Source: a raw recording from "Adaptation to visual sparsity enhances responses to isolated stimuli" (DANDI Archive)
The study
The authors use two-photon imaging of genetically targeted motion-vision neurons in the optic lobe of living, head-fixed Drosophila viewing light and dark patterns. They ask whether and how these neurons adapt to stimulus sparsity, that is, whether contrast changes are rare and isolated or dense.

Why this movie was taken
It is one of many recordings, across flies and cell types, collected to compare responses to different visual stimuli; it was not chosen for what it shows and may be uneventful. Mi1 neurons (ON-pathway medulla cells) express jGCaMP7b (brighter = more calcium; genotype +;+;R19F01_UASGC7b) in a female, 2-7 days old. Top: fluorescence in one optical plane. Bottom: difference from each pixel's clip median (grey none, white brighter, black dimmer). It shows the first minute (0-59.69 s) of 15 min; 195 frames, each averaging 4 raw frames, about 0.31 s apart at the stated 13 frames/s (the file also carries a conflicting rate of 3). Images are background-subtracted and smoothed. Scale, stimuli and stimulus times are not recorded; orientation may be rotated or mirrored. Paired black-white edges may be tissue motion, faint stripes stray stimulus light, speckle photon noise; alignment jumps were undone in 2 raw frames, and others may remain.

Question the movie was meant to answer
Does Mi1 calcium change while the fly is in the visual stimulation experiment, and if so where, when and in which direction?

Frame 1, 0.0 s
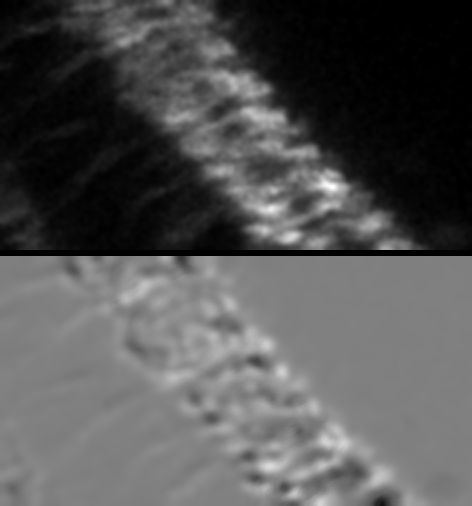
Mi1 neurons carry brightness-increase signals through the fly's medulla, with about one cell per column, so their array maps visual space. In other work, L1 releases less glutamate when light increases, which relieves inhibition on Mi1, with GABAergic inhibition also shaping the response (PMC6845231). Mi1 then depolarizes, calcium enters, and its cholinergic terminals excite T4 motion detectors. Mi1 arborizes mainly in layers M1, M5 and M9/10. The bright band is one such layer, made of repeating columnar arbors, and thin, dim neurites leave it on one side only. That fits the proximal M9/10 terminals, with axons running back toward M5 and perhaps reaching the faint glow at their far end, although orientation is not recorded. The experiment asks whether this calcium signal depends on how sparse or dense contrast changes are.

The arbors already give clear jGCaMP7b signal, brightest in a few columns toward one end of the band. Uneven expression, focus or resting calcium could explain this as well as activity. Averaged over the band, the terminals sit about 10% above their clip median, and most columns share this, although a fine mosaic of brighter and dimmer patches is laid over it. Light-dark pairs along arbor edges and streaks along the axons show that the tissue sits slightly off its median position, which accounts for the mosaic but not for the raised average. One frame cannot say whether this is a response or simply a high starting level.

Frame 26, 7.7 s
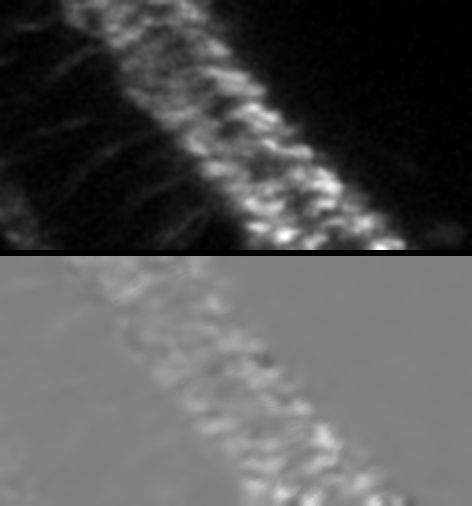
The Mi1 terminals are cycling: their shared calcium signal peaks at 3.7, 5.8 and 7.7 s and dips at 4.6 and 6.8 s, so 7.7 s is the third crest of a rhythm of about 2 s. Each dip takes the band average from about 15% above its clip median to 3-10% below it, and nearly all columns rise and fall within the same third of a second. The axons follow in the same proportion, from about 19% below median at 6.8 s to 10% above at 7.7 s, although their dimness makes this hard to see. Mi1 cells are therefore probably depolarizing and repolarizing together along terminals and axons.

The rhythm rides on a slower decline from an early maximum near 0.9 s, about 25% above median, which could be a response to the start of stimulation or of the scanning laser, or a settling baseline. Stray stimulus light would add equally everywhere rather than scaling with arbor brightness. Focus changes or sideways shifts would not keep returning on schedule while the arbor pattern stays the same. A repeating light-dark stimulus, relieving and restoring L1's inhibition of many Mi1 cells, is the simplest guess, but without stimulus times it cannot be called a visual response.

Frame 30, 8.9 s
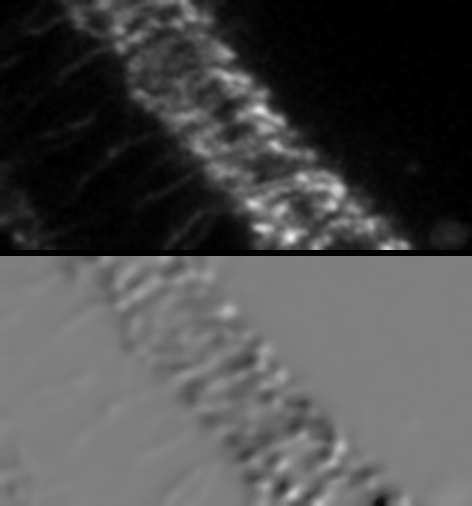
The Mi1 terminals lose their shared calcium elevation over this second. Most columns are still above median at 8.0 s, drop mainly between 8.0 and 8.3 s, and by 8.6 s many lie at or below it, with the middle of the band dimming clearly. Because the arbors keep nearly the same sharp pattern while they dim, a real calcium fall is somewhat more likely than a focus change. Mi1 cells probably repolarized together, closing calcium channels while pumps and buffers cleared calcium, as would happen if light fell and L1 inhibition returned; without stimulus times, this remains a guess.

By 8.9 s, terminals and axons have shifted together slightly, so the stronger light-dark pairs at the arbor edges mostly report tissue movement, not neighbouring columns responding oppositely. The arbors at 7.7 s were also blurred, which probably made that rise look more even across the band than it was.

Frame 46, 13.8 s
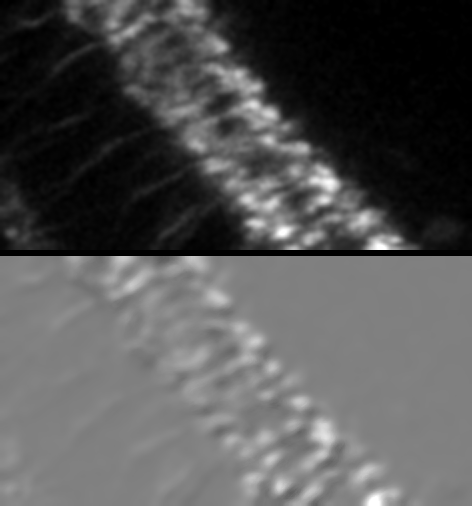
The Mi1 terminals keep their rhythm, raising and lowering calcium together in three more cycles, with crests at 9.8, 12.0 and 13.8 s and troughs at 10.8 and 12.9 s. The spacing stays near 2.05 s, the same as before 8.9 s, so these rises are regular rather than scattered. The crests lie about 10% above median and the troughs 12-18% below it. In the first cycle the same arbors stay sharp and nearly in place, which a focus change would not allow, and the axons brighten and dim in step. Mi1 cells probably depolarized and repolarized together, and each fall takes about a second, plausible for calcium clearance and jGCaMP7b decay.

The tissue also moves in the middle of this. Between 11.4 and 12.3 s the layer slides along its own length and the arbor pattern changes, while the terminals at the brightest end light up and a faint rounded body beside them fades, so the plane has shifted too. The calcium cycle runs straight through this movement without losing its timing, dimming at 12.9 s and brightening again by 13.8 s in the new arbor pattern. Movement therefore redraws the mosaic but is unlikely to generate the rhythm. A periodic stimulus would explain such regularity; no stimulus record ties it to vision.

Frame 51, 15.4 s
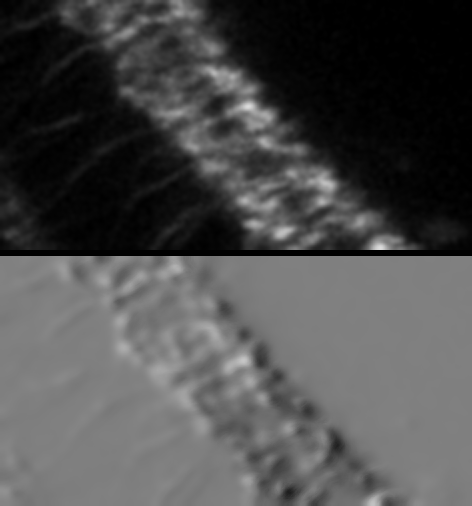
The Mi1 terminals go through the falling half of another cycle, about 2 s after the previous one. The signal eases slightly by 14.2 s, drops most steeply by 14.5 s, and reaches about 16% below median at 15.1 s. The arbor pattern stays recognizable and the axons dim by a similar proportion, so Mi1 cells probably repolarized and cleared calcium together. Returning L1 inhibition as light fell could do this, but no stimulus record tests it.

The fall does not reach every column at once. The oval and the columns beside it bottom out near 14.8 s, the middle near 15.0 s and the brightest end near 15.3 s. The neighbouring axons show the same order, those near the opposite end recovering by 15.4 s while those nearer the brightest end are still dim. Columns looking at different parts of the visual field may have been driven in sequence. The brightest end also changed during the earlier focal shift, so returning focus remains possible for that end alone.

At 15.4 s the whole layer has moved toward its axon side, brightening that margin and darkening the opposite one. This is displacement, not opposite calcium responses in two sublayers. With the shift allowed for, the band is still about 13% below median, so recovery has barely begun.

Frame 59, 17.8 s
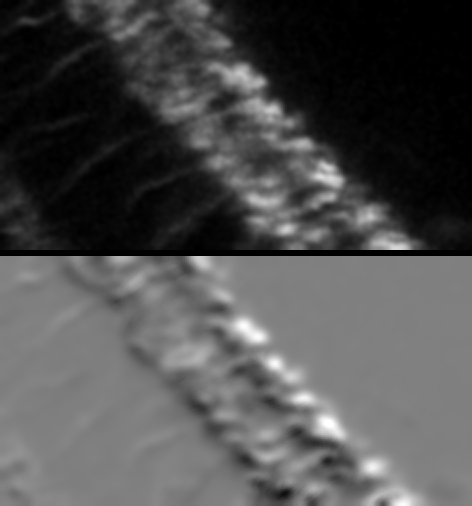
The Mi1 terminals complete one more strong calcium cycle while the tissue swings back and forth. The band average climbs from about 16% below median at 15.1 s to 11% above it at 16.0 s, then falls to 18% below by 16.9 s, on the same 2 s timing as before. The axons rise and fall with it, by a similar proportion. The crest spreads over most columns, and the brightest end holds its elevation longest, to about 16.6 s. Mi1 cells probably depolarized and repolarized together again; by 17.8 s the signal has recovered only to about 7% below median.

Movement supplies the strongest edge contrast. The terminals swing away from their axons by 15.7 s, drift back toward them by 16.9-17.5 s, then jump away again by 17.8 s. Each reversal swaps which margin is bright and which is dark, and the axons shift too. Columns responding to light would not be expected to displace their own axons. The brain is probably being pushed by head or proboscis muscles or hemolymph pulsation, none of which is visible here. At 17.8 s the bright outer terminals look blurred and have dark partners, so they do not show a new Mi1 response.

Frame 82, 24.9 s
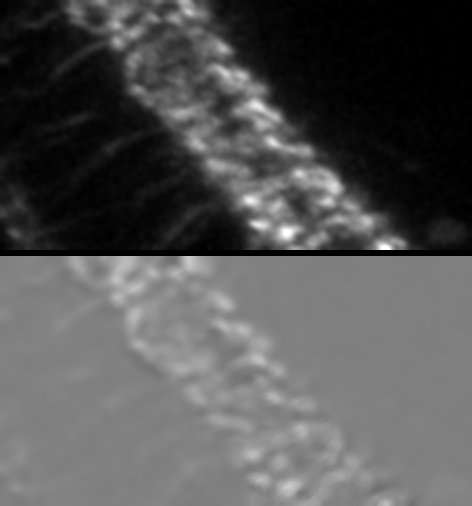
The Mi1 terminals lose their 2 s rhythm and change calcium slowly instead. From about 18 s no cycle stands out: the signal hovers just below median to 19.4 s, sinks to about 20% below at 22.8 s, then climbs steadily over about 2 s to 12% above by 24.9 s, with nearly the whole band bright. If the rhythm was stimulus-driven, the stimulus has probably changed, but nothing recorded here reports that.

The low period is uneven. The columns around the dim oval and toward that end fall by 25-35%, while parts of the middle and brightest end stay near median. The axons fall only about 5%, unlike in the rhythmic period when they matched their terminals, so some of this dimming may be tilt or slow defocus. Dark patches at the outer margin, beside the oval at 21.5 s and near the brightest end at 22.5-23.7 s, could reflect separate columnar drive or the same tilt.

The final rise is stronger evidence for calcium. Both margins and the interior brighten with few dark partners, the arbors stay sharp close to their usual position and pattern, and the axons brighten too. Mi1 cells probably depolarized together, as a shared luminance increase would cause, though a smaller focus change could contribute.

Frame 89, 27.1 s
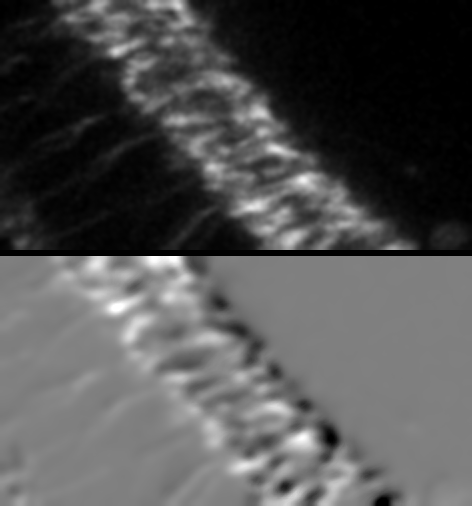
The Mi1 layer slides along its length and through the focal plane, so the microscope now samples slightly different parts of these arbors. The pattern starts changing after 25.2 s, and by 26.8-27.1 s rounded clusters have given way to streaks crossing the layer. One axon segment fades while others sharpen, and bright terminals at the brightest end drop out. Calcium alone would not redraw arbors and axons together. The rise to 24.9 s had already finished in the usual pattern, so this movement does not account for it.

A calcium fall is probably embedded here. The band average stays near 12% above median to 25.5 s and slips to about 2% below by 26.8 s, with the axons dimming somewhat as well. Mi1 cells were probably repolarizing and clearing calcium, though the changing plane could contribute.

By 27.1 s the layer has shifted toward its axons, brightening that margin and darkening the outer one. The band average recovers slightly, mainly in the columns at the end opposite the brightest one, which stand about 30% above median. With the plane so different from usual, this cannot be called a new calcium rise.

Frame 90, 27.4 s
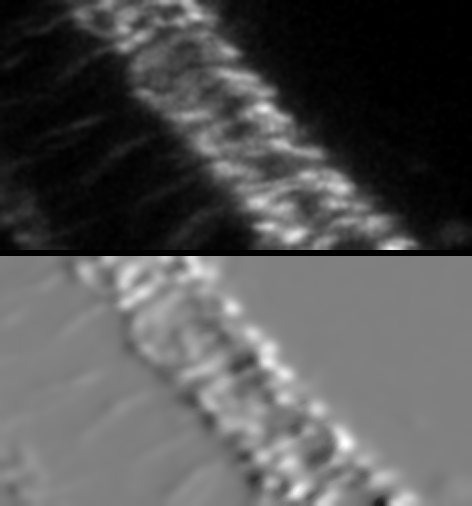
The Mi1 layer snaps back away from its axons within about 0.3 s, so the margin contrast is mechanical displacement rather than a calcium response. The outer terminals, dark at 27.1 s, become a row of bright spots, while the axon-side margin darkens. The jump is about 8% of the band's width. Calcium clearance and jGCaMP7b decay could not plausibly move both edges of the arbor band in one direction so quickly.

The same jolt brings the tissue back to its usual depth. The crossing streaks break into clusters, the dim, finely textured oval reappears, and the arbor pattern again matches the one at 24.9 s, though slightly blurred. The visible axons barely move sideways, as expected if they slide along their own length. A head or proboscis muscle twitch is a possible cause, but none is visible.

Inside the band the average signal is about 11% above median, up from 4% at 27.1 s, and most columns share the elevation. Mi1 calcium may be raised, but the plane changed in the same instant, so the step itself cannot be credited to the cells.

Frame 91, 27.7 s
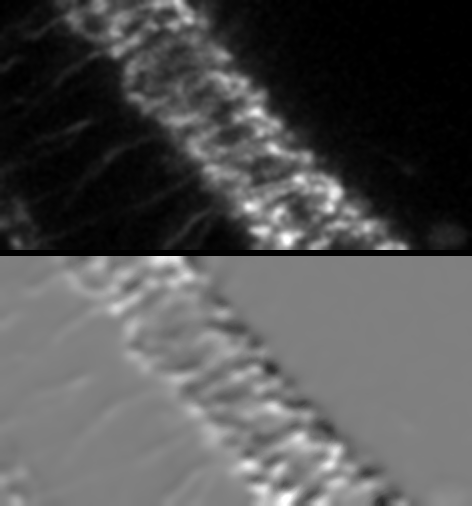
The Mi1 layer rebounds toward its axons within about 0.3 s, so this is again tissue movement rather than a calcium response. The outer terminals change from a row of bright spots to a dark margin while the axon-side edge brightens, and the axon segments shift the same way, roughly along their own length. That supports sliding along the axons. A brief muscle twitch could produce such a there-and-back jolt, though its source is not visible.

The arbors are sharper now, so some of the elongated texture at 27.4 s was probably motion smear. Once the shift is allowed for, the arbor pattern closely matches both 27.4 and 24.9 s, and the dim, finely textured oval is still there. The rebound is therefore mainly sideways, with the tissue still near its usual depth.

Allowing for the shift, the band average remains about 8% above median, so the Mi1 terminals have changed little in calcium across the rebound. The interior stripes and the bright spots near the brightest end mostly follow the displaced arbors, so separate calcium drive in those columns cannot be inferred.

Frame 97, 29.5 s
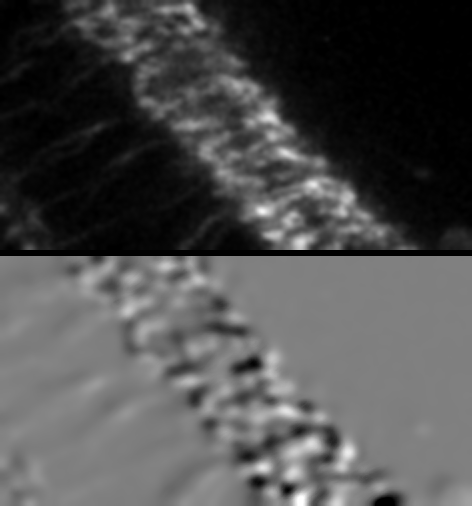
The Mi1 terminals lose calcium signal steadily while the layer slides along its own length. The band average falls from about 8% above median at 27.7 s to 7% below at 29.5 s, with no sudden step, and the axons also end about 8% below. A shared decline of this kind is what clearance after a common elevation would give, so Mi1 calcium has probably fallen modestly.

Between 27.7 and 28.0 s the terminals drift back away from their axons, so the strong margin contrast relaxes. The arbors are soft at 28.0-28.3 s and sharpen by 28.6 s. From there the band, axons and rounded body move together toward the brightest end, by more than a tenth of the band's width.

From 28.9 to 29.5 s the mosaic is almost frozen. Its darkest patches, one near the outer margin midway along the band and others toward the brightest end, lie beside bright partners. They mark arbors that have slid off their usual positions rather than neighbouring columns going silent. The aligned pattern differs somewhat from that at 28.3 s, so a small depth change probably adds to the decline.

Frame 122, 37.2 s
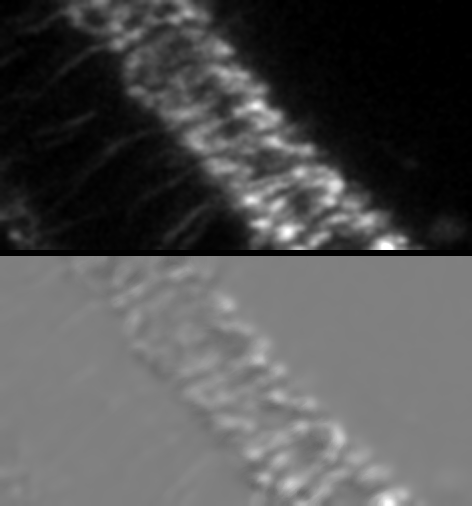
The Mi1 terminals show two coherent changes here: a slow shared dimming, then a faster shared rise. The signal holds 6-9% below median to 31.4 s, with the layer still displaced along its length, then sinks to about 24% below at 33.5 s. Much of that fall comes while position hardly changes, and the axons drop about as far, so Mi1 calcium was probably falling. The arbor pattern does alter between 31 and 35 s as the layer starts to slide back, so a focus contribution cannot be excluded. The signal stays about 20% low to 36.0 s, lowest at the end opposite the brightest one, where columns lose up to 40%.

The rise takes about 1.2 s, from 36.0 to 37.2 s, and ends 4% above median with few dark partners. It begins by 36.3 s, when the layer is still as displaced as before, so the return to its usual place along its own length cannot be the whole cause. The axons brighten too, though less in some places. Mi1 cells have therefore probably depolarized together, as shared brightening would cause, although a slight focus difference remains possible and no stimulus record links it to vision. The dim oval remains in this near-median position, so it is probably normal arbor structure.

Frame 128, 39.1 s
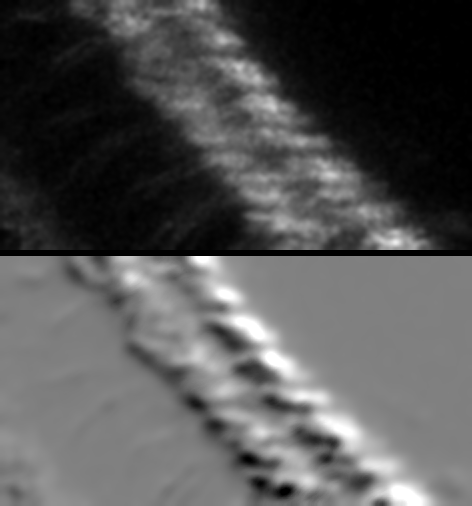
The Mi1 terminals keep and slightly extend the shared calcium elevation of 37.2 s while the tissue begins to move. At 37.5 and 37.8 s the band average stays 3-4% above median, even as the outer margin flips from slightly dark to bright with small opposite shifts. It then rises to about 12% above by 38.8 s. Persistence through opposite shifts strengthens the case that Mi1 cells had depolarized together, although a slight focus difference remains possible, especially for the later increase.

By 38.2 s the arbors soften and the elevation becomes patchy. At 38.5-38.8 s they sharpen into a finer mosaic, with bright outer terminals beside dark partners, because the layer is sliding along its own length away from the brightest end, by about a tenth of its width. No decay is seen beneath this mosaic.

Between 38.8 and 39.1 s the layer lurches away from its axons by a further tenth of its width: the outer margin more than doubles in brightness, the axon-side margin halves, and arbors and axons blur. This resembles the 27.4 s jolt, so the bright outer terminals report displacement, not a Mi1 response; a muscle twitch is a possible but unseen cause.

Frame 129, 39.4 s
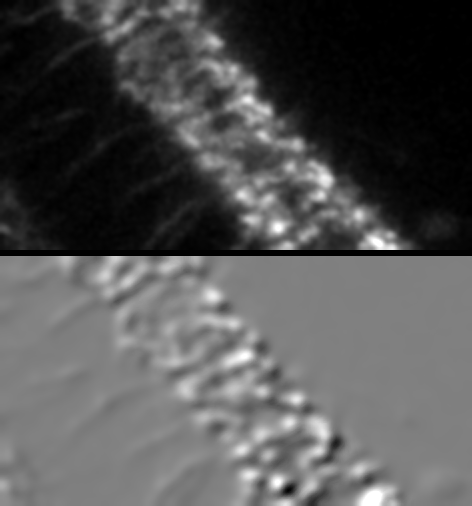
The Mi1 layer rebounds toward its axons within about 0.3 s, completing another there-and-back jolt, so the large change here is mechanical rather than a calcium response. The outer terminals lose their continuous bright rim and now carry small dark patches outside bright spots, while the dark axon-side margin disappears. The layer is back at its usual distance from the axons, but it is still displaced along its own length by nearly a tenth of its width, as it was just before the jolt. Arbors and axons sharpen together, so the horizontal streaking at 39.1 s was mostly motion smear. The rounded body near the brightest end also reappears faintly.

Inside the band the bright and dark spots come from this lengthwise displacement and do not mark separately driven columns. Averaging over them cancels most of that effect, and the average is still about 8% above median across the whole length of the band. The calcium elevation seen at 37.2-38.8 s therefore probably persists in the Mi1 terminals. The axons are close to median, though, and a small depth difference could raise the terminals alone, so this is moderate support.

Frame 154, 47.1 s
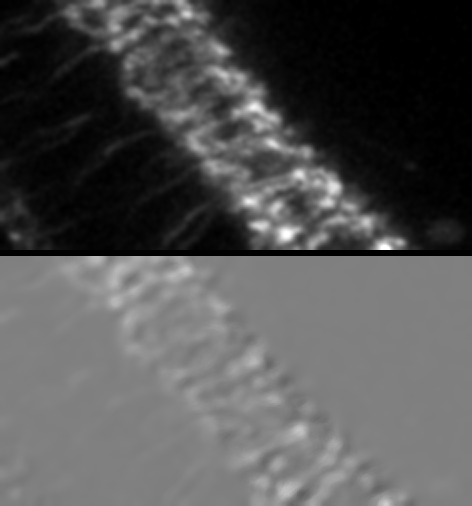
The Mi1 terminals hold a modest shared calcium elevation throughout this interval. Once shifts are allowed for, the band average stays 3-10% above median from 39.7 to 47.1 s and never drops below it, in contrast to the deep low period before 36 s. No 2 s rhythm is visible. Mi1 cells probably stayed somewhat more depolarized than their clip median, as a steadier, brighter scene would cause, although a slow baseline change could look similar. Near 46.8-47.1 s the columns at the end opposite the brightest one rise further, to about 25% above median, while the others hardly change, and their axons brighten a little just before. Local drive is possible there, but this end is also sensitive to small tilts.

The strongest contrast is mechanical. The layer edges toward its axons by 43.1 s, darkening the outer margin. At 44.6 s it has slid along its own length and reproduces almost the same bright and dark spots seen at 39.4 s. By 45.8 s it has moved away from the axons, lighting the outer rim. A repeated mosaic suggests the tissue revisits one displaced position.

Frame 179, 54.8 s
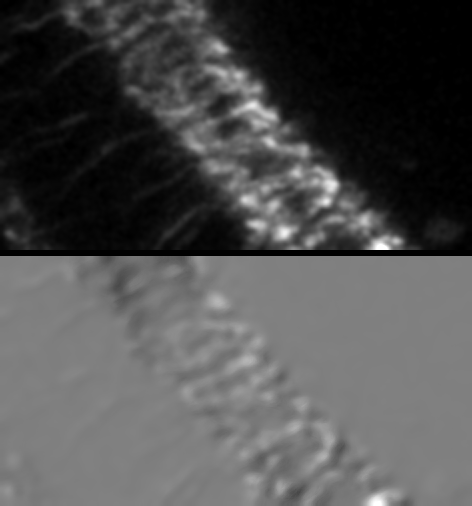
The Mi1 terminals keep their shared calcium elevation for several more seconds and then lose it. The band average stays 4-7% above median from 47.4 to 50.5 s, reaches about 10% at 51.1 s, and falls to just below median by 52.3 s. It stays there and ends about 5% below at 54.8 s. Mi1 cells probably repolarized and cleared calcium around 51-52 s, although the layer was swinging at the time.

The margin changes are mechanical. From 47.7 to 49.8 s the layer has slid slightly toward the brightest end, giving a nearly fixed mosaic with a dark outer edge there. By 51.1 s it has swung away from its axons, lighting the whole outer rim, and by 52.3 s it has largely returned.

From 53.5 to 54.8 s the arbors are sharp near their usual place, yet terminals at the end opposite the brightest one lie about 20% below median while the rest stay close to it. The axons leading there are also about 10% low at 54.8 s, which favours a real calcium fall in those Mi1 cells, as if their part of the visual field darkened. Tilt left after the swing remains possible, because the rim of the dim oval also fades. One outer terminal cluster beside the oval stays above median through both shifts from 48.3 s; locally raised calcium is possible there, but unproven.

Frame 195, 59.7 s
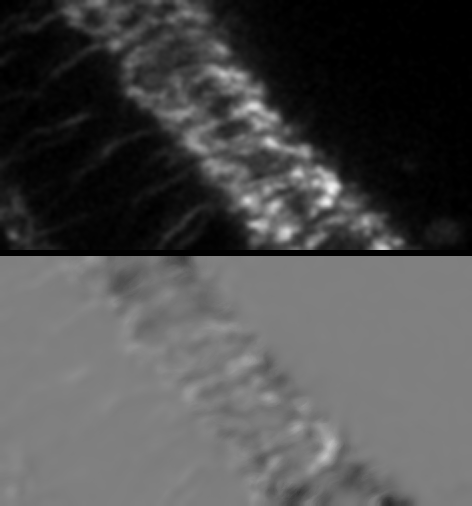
The Mi1 terminals brighten in sequence along the band, the clearest sign so far that different columns are driven at different times. At 55.4 s the band is about 11% below median, lowest at the end opposite the brightest one. Columns there rise first, from about 30% below to 14% above median by 55.7 s. The oval's columns follow at 56.0 s, and the middle and nearby columns at 56.3-56.6 s. The brightest end meanwhile dims until 56.0 s and only partly recovers by 56.6 s. The axons light up in the same order. The layer hardly moves, and a uniform change of focus would not travel. Mi1 cells in neighbouring columns probably depolarized one after another, as a bright edge crossing their part of the visual field would cause. The arbor pattern at the leading end also changes slightly, so a tilt spreading along the band is not ruled out, and no stimulus record ties the rise to vision.

The elevation lasts to 57.2 s and then fades smoothly to about 10% below median by 59.7 s, so Mi1 cells probably cleared calcium together. At that point the layer sits at its usual position and most columns are low, more so at both ends. The axons are about 4% below median and fall with the terminals. The outer cluster beside the oval loses its elevation after 58.8 s, with the rest.

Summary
Mi1 neurons relay brightness increases through the medulla. In other work, light reduces L1's glutamate release, Mi1 depolarizes, calcium enters (PMC6845231), and its terminals excite T4 motion detectors. Here a layer of Mi1 arbors, probably M9/10, stays recognizable for a minute while two processes change its jGCaMP7b signal.

First, many columns brighten and dim together. Until about 17 s they do so rhythmically: crests at 3.7, 5.8, 7.7, 9.8, 12.0, 13.8 and 16.0 s, about 2.05 s apart at the stated frame rate, each about 25-30% above the neighbouring troughs. The rhythm then stops. Slower changes follow: low near 22.8 s, high at 24.9-25.5 s, low at 33-36 s, a rise by 37.2 s, a modest plateau to about 51 s, then a fall. At 55.7-56.6 s a rise travels along the band from one end. Mi1 cells probably depolarized and cleared calcium each time.

Second, the tissue moves. It jolts away from its axons and back at 27.1-27.7 and 38.8-39.4 s, and slides along its own length at 28-36 s and repeatedly at 38-50 s. Arbors and axons move together, and in the jolts opposite margins exchange sign, so this contrast is mechanical. The layer ends at its usual place with most columns about 10% low.

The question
The movie answers in part, and more firmly for the first 17 s than for the rest. Mi1 calcium almost certainly changes, in both directions, across the whole band. The best evidence is the 2 s rhythm. Terminals and axons follow it in proportion to their brightness, which added stray light would not do. The arbor pattern is the same at crests and troughs, tissue shifts do not follow the rhythm, and a faint rounded body in the same frames does not share it, which argues against laser flicker. The rises at 23-25 and 36-37.2 s are probably calcium with some focus contribution. Local responses are less secure; the travelling rise at 55.7-56.6 s is the best candidate. A strict rhythm suggests a periodic stimulus, but without stimulus times none of these changes can be called visual or related to stimulus sparsity.

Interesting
1. The rhythm is regular for seven crests, nearly synchronous across columns, and then absent for the remaining 40 s. A repeating full-field or wide pattern followed by a different stimulus would explain this; an internal rhythm is possible. I am confident in the rhythm, not its cause. Aligning it to stimulus times and recording in darkness would decide.

2. At 55.7-56.6 s columns and their axons brighten one after another while the brightest end first dims. A moving edge would do this, as Mi1 columns map visual space. I am moderately confident, because a small tilt at the leading end accompanies it. Repeating known moving edges with a calcium-insensitive red marker would test it.

3. The layer jolts and rebounds within about 0.3 s, partly along its axons. This suggests brief muscle pulls on the brain. The movement is clear, its source a guess. Filming the proboscis and legs, or immobilizing the head muscles, would test it.

4. A dim, finely textured oval persists in the band, and a faint rounded body lies beyond its outer margin. The oval carries the same rhythm, so it contains Mi1 processes, perhaps more sparsely labelled. The body does not, so it is either not Mi1 or a soma with little calcium change. A z-stack with neuropil and nuclear markers would decide.

